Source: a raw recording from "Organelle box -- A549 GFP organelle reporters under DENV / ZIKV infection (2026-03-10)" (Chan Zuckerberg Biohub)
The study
A collection of live A549 human lung adenocarcinoma cells, each well carrying one GFP-tagged organelle marker, imaged in 3D every 6 h on a spinning-disk confocal in two uninfected wells, a Dengue-infected well and a Zika-infected well. It allows organelle and cell appearance to be compared across these conditions.

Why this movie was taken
It is one of 32 uninfected control fields with this marker (wells A1 and B1); this one is from well A1. Nobody chose it for what it shows, and it may be uneventful. Left panel: GFP-tagged NPM1, a nucleolus marker, as a maximum projection that may not span the cells' whole depth, reduced in size, shown with gamma 0.7; the brightest parts can saturate. Right panel: label-free phase of the same field, one plane, reconstructed from brightfield. No channel reports infection. 0.353 µm per pixel. Only 4 frames, at 0, 6, 12 and 18 h after the first, so cells can move, divide or detach unseen between frames. Contrast is fixed; bleaching, drift and focus are not corrected. Fields of one well may overlap and are not independent replicates.

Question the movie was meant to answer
Without added virus, what do the NPM1 signal and the cells' shape, number and position look like over 18 h, and does anything change?

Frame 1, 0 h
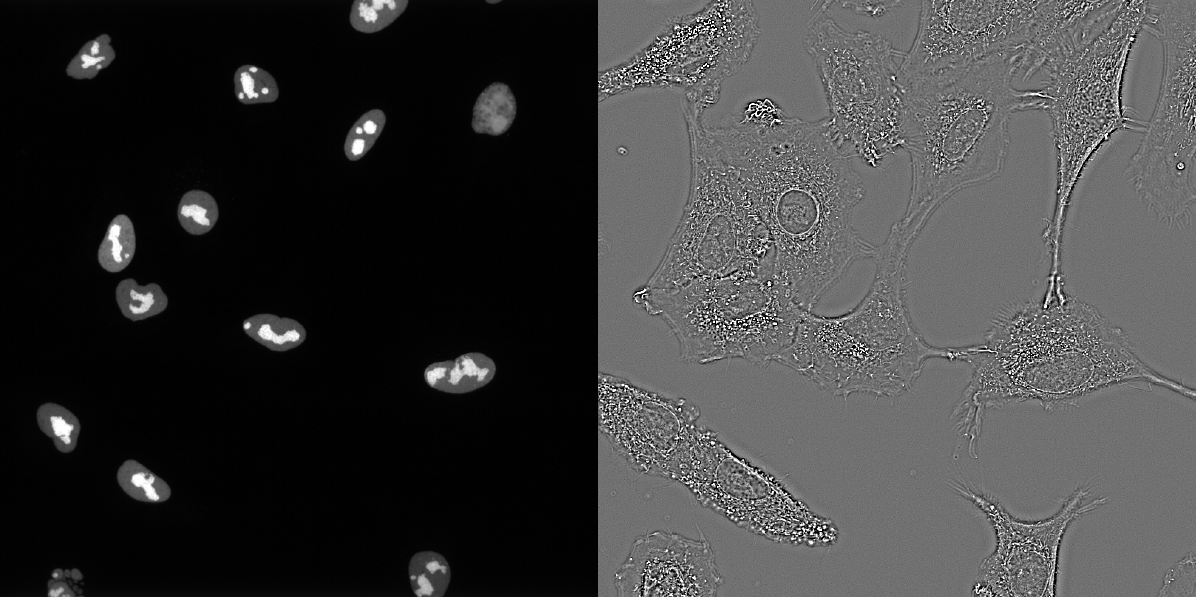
These A549 lung epithelial cells carry GFP-tagged NPM1, a protein that concentrates in the granular outer region of the nucleolus. There, RNA polymerase I transcripts are processed and assembled into ribosomal subunits. NPM1 also exchanges with the nucleoplasm, so its distribution is sensitive to rRNA synthesis, stress and cell-cycle stage: in other cells, nucleoli disassemble at mitosis, and nucleolar stress moves NPM1 into the nucleoplasm (PMC5133708). Here no virus has been added, so the field sets the baseline against which Dengue and Zika wells can be compared.

The cells are subconfluent, flat and adherent, some clustered, others stretched into long processes. In most of about fourteen nuclei, NPM1 is packed into one to several compact or lobed nucleoli over a dimmer nucleoplasmic pool, as expected of interphase cells making ribosomes, although shape alone does not measure output. The variety of lobes and satellites probably reflects nucleolar fusion and differing numbers of active rDNA clusters.

One spindle-shaped cell is probably in prophase. NPM1 has left its nucleoli and fills a large nucleus (about 220 µm²), interrupted by dark mottles that could be condensing chromatin, yet it stops sharply at the nuclear edge, so the envelope still holds it. The cell is also drawn in between taut fibres, as in cells loosening their adhesions before division. Stress is less likely, as the neighbours keep normal nucleoli.

At the lower edge, a partly visible nucleus is ringed by at least seven small NPM1-positive bodies, probably micronuclei left by faulty division, in a well-spread cell.

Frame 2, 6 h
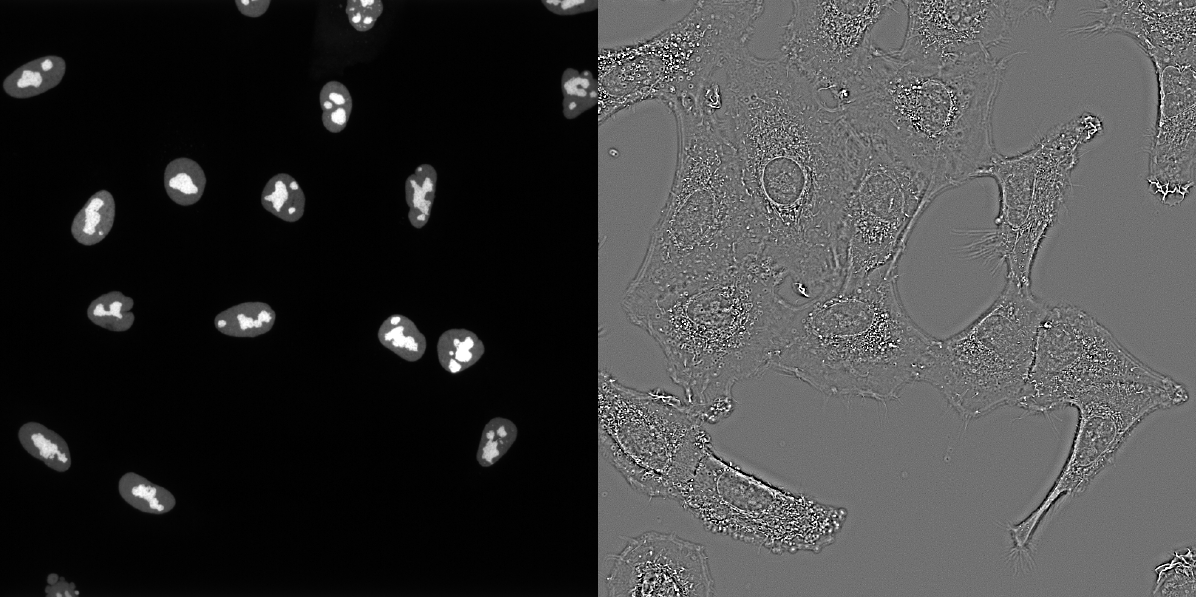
Most cells stay in interphase and crawl, and their nucleoli keep their identity as they reshape. The three-nucleolus nucleus still has three, and an arc-shaped nucleolus has become two linked lobes. NPM1 exchange and slow coalescence within a persistent body would give this, and there is no sign of widespread nucleolar stress. One cell has probably migrated about 40 µm into the main cluster, carrying its angular nucleolus and satellites.

The population is also cycling. At the top edge, one cell has NPM1 spread faintly through its cytoplasm, with fine NPM1 specks and several small bodies inside its nucleus. It has probably just left mitosis: NPM1 released at division is still being imported, and nucleoli are re-forming from small precursors. Freshly divided pairs in another uninfected field look the same.

Where one large, lobed nucleus of about 270 µm² lay at the right of the group, two nuclei of about 200 µm² now occupy cells that abut along a shared border. Both match the earlier nucleus in NPM1 level, so division between frames is likely. The visible nuclei rise from about fifteen to eighteen, partly through entry at the edges.

No nucleus is diffuse now. The nearest candidate for the probable prophase cell is a slender cell, still reaching toward the same neighbour, whose lobed nucleus holds a long, ragged nucleolus. It may be one daughter, but no sister can be assigned. The dim nucleus cut by the lower edge at 0 h has probably moved up beside the new pair. The nucleus ringed by small bodies persists in its spread cell, making early death less likely.

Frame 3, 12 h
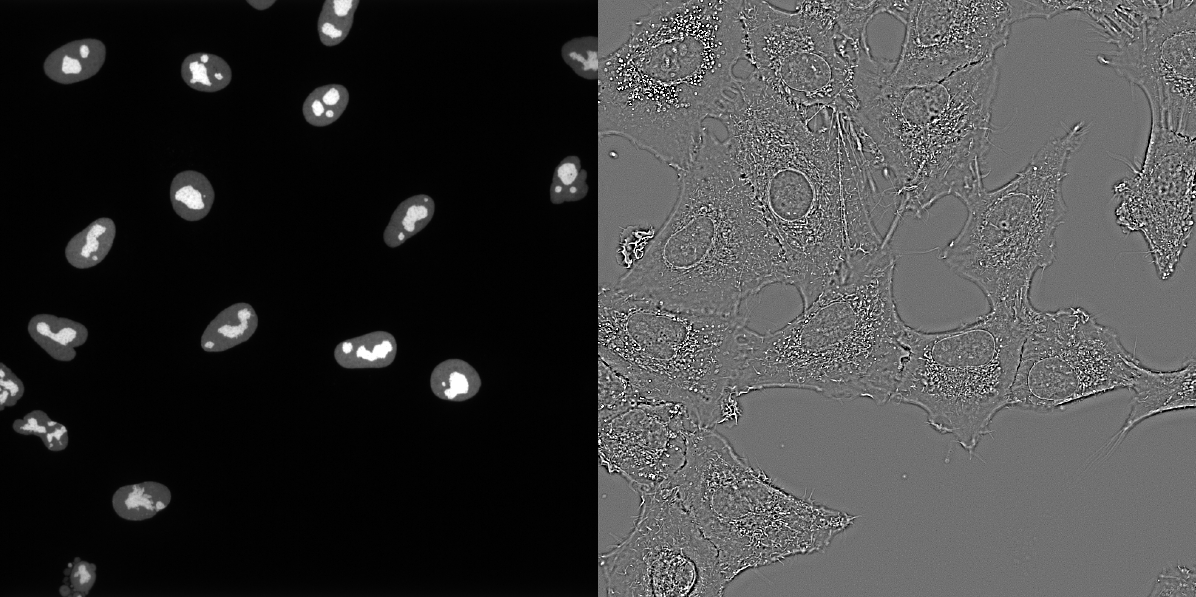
The cells keep migrating, and interphase nucleoli reshape without breaking down. The three-nucleolus nucleus has rotated but keeps all three, and the nucleus with an angular nucleolus and two satellites has probably moved some 50 µm up through the cluster, leaving stretched strands behind its cell. In the possible sister pair, the cells still touch but their nuclei are further apart; one nucleus's lobes and satellites have become mostly one rounder mass, consistent with coalescence. The top-edge cell has cleared NPM1 from its cytoplasm, and its nucleus now holds large nucleoli in place of specks, as expected once import and nucleolar assembly are complete.

Another cell has probably divided near the lower left. Where an oval nucleus with one long nucleolus lay, there is now a smaller dumbbell-shaped nucleus (about 160 µm², from 200) with fragmented nucleoli, and a second one like it beside it, cut by the field edge. Irregular shape and scattered nucleoli fit early G1, and both have similar NPM1 levels. Entry of the second cell from outside remains possible.

The nucleus at the bottom edge has moved further into view, still ringed by small NPM1-positive bodies, one with its own bright spot. Its cell remains spread, again favouring lasting abnormality over acute death.

The slender cell that may derive from the probable prophase cell stays nearby with an elongated nucleolus. About eighteen nuclei remain visible, with cells crossing the borders. No mitosis is captured.

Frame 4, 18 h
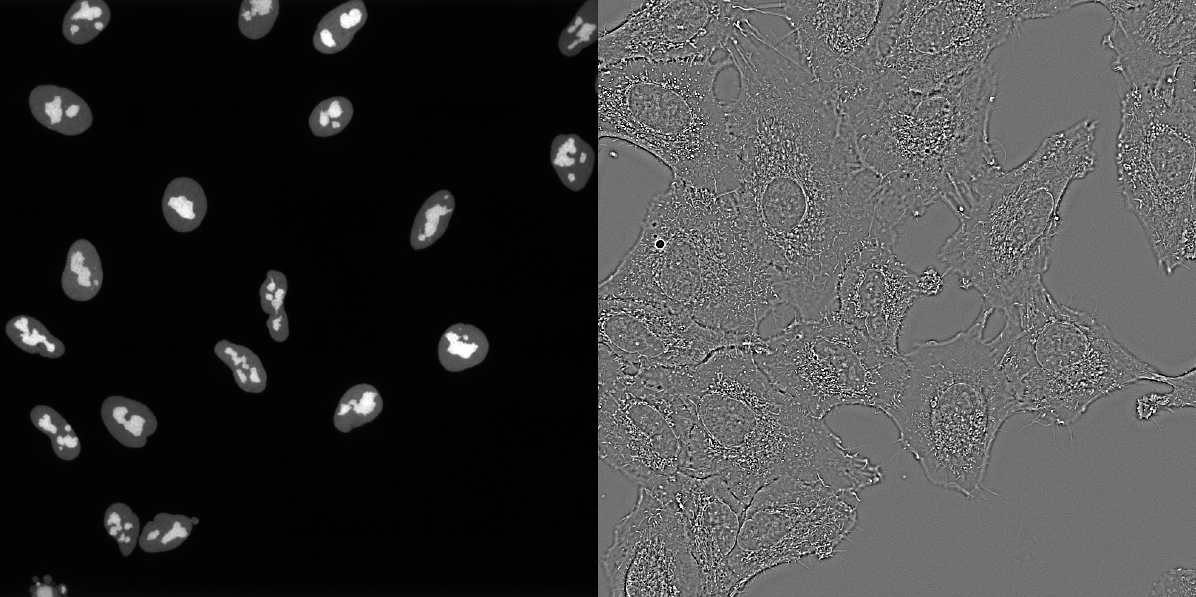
Two more cells have probably divided. In the central cluster, the broad cell whose nucleus held a curved nucleolus and one satellite has been replaced by two smaller neighbours. Their narrow, indented nuclei (about 180 and 200 µm², from 240) each contain several small NPM1 bodies. In other cells, NPM1 disperses at mitosis and nucleoli re-form as many small bodies that fuse over the following hours (PMC6879204), so this looks like a G1 pair. Division itself fell between frames, and immigration remains possible.

A second close pair near the lower edge is probably the daughters of the nucleus with the ragged nucleolus. The notched nucleus nearby is better explained as the notched, arc-nucleolus nucleus that lay further up, having moved about 40 µm. One of the pair bears a small NPM1-positive bleb or micronucleus, hinting at a segregation error.

Elsewhere interphase nucleoli persist and some join. In the three-nucleolus nucleus, the two larger bodies now touch, and in another nucleus a satellite joins its lobed neighbour by a thin bridge as its cell advances into open space; both suggest fusion, unless overlap in projection mimics it. The rounded, nearly stationary nucleus now covers about 240 µm², up from 180 at the start, through growth or flattening.

About twenty nuclei are visible, up from eighteen, through probable division and edge crossing. Over 18 h, this control shows motility, cell cycling and slow nucleolar remodelling, without field-wide NPM1 dispersal.

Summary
NPM1 exchanges between the nucleoplasm and the granular nucleolar layer where ribosomal subunits are assembled, so its pattern follows nucleolar organisation. From 0 to 18 h, nearly all these A549 nuclei kept interphase nucleoli while the cells crawled, spread and rearranged contacts. Some nuclei remain recognisable throughout: a rounded, nearly stationary one keeps a single main mass while its outline grows from about 180 to 240 µm², and another keeps three nucleoli until 12 h, two of which touch by 18 h, plausibly by fusion.

The cells were also cycling. At 0 h one spindle cell, probably in prophase, had lost its nucleoli while NPM1 stayed within its nucleus. At 6 h a top-edge cell held NPM1 in its cytoplasm and as specks in its nucleus, as in recent mitotic exit, and looked normal by 12 h.

Two cells replaced one by 6 h, again near the lower left by 12 h, and twice more by 18 h. All four are probable divisions, though cell separation itself was never captured. Visible nuclei rose from about 15 to 20.

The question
The movie answers partly. All four frames show NPM1 concentrated in compact or lobed nucleoli over a dimmer nucleoplasm, with no field-wide dispersal. The 0 h spindle cell and the 6 h top-edge cell depart from this, and both fit stages of the cell cycle. Cells stay adherent, changing between spread and elongated shapes and shifting position (some nuclei by 40–50 µm in 6 h), and none is clearly seen rounded up or dying. Nuclear number rises from about 15 (0 h) to 18 (6 and 12 h) and 20 (18 h), through probable division plus edge crossing, so this is not a growth rate. Six-hour gaps hide mitosis, detachment and identity swaps. Saturation and uncorrected focus or bleaching limit intensity claims. One field cannot define the control range, or show how infection differs.

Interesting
1. The spindle cell's diffuse, mottled NPM1 at 0 h best fits prophase: the nucleus is large and still holds its NPM1, and the cell is drawn in between fibres. In chicken cells, NPM1 leaves chromatin at the very start of prophase, without signalling stress (PMC8823707). Confidence is moderate; its fate is uncertain, because one possible daughter stays nearby but no sister can be assigned. Imaging every 5–10 min with a DNA dye and a cell-cycle reporter would separate mitosis from transient stress.

2. The nucleus at the lower edge is ringed by small NPM1-positive bodies from 0 h and is still there at 18 h in a surviving cell. It may be a lasting product of missegregation, with micronuclei containing rDNA or merely imported NPM1; a bright spot inside some bodies makes rDNA worth testing. Persistence is fairly certain; the cause is not. DNA and lamin staining with rDNA FISH would test this.

3. Three of the probable daughter pairs, one at 12 h and two at 18 h, have narrow or indented nuclei, most with several small nucleoli, unlike the compact or curved bodies of their presumed parents. In HeLa cells, nucleoli become fewer and larger as the cycle proceeds (PMC6879204). Confidence is moderate. Tracking daughters for a full cycle, counting nucleoli in 3D, would test it.

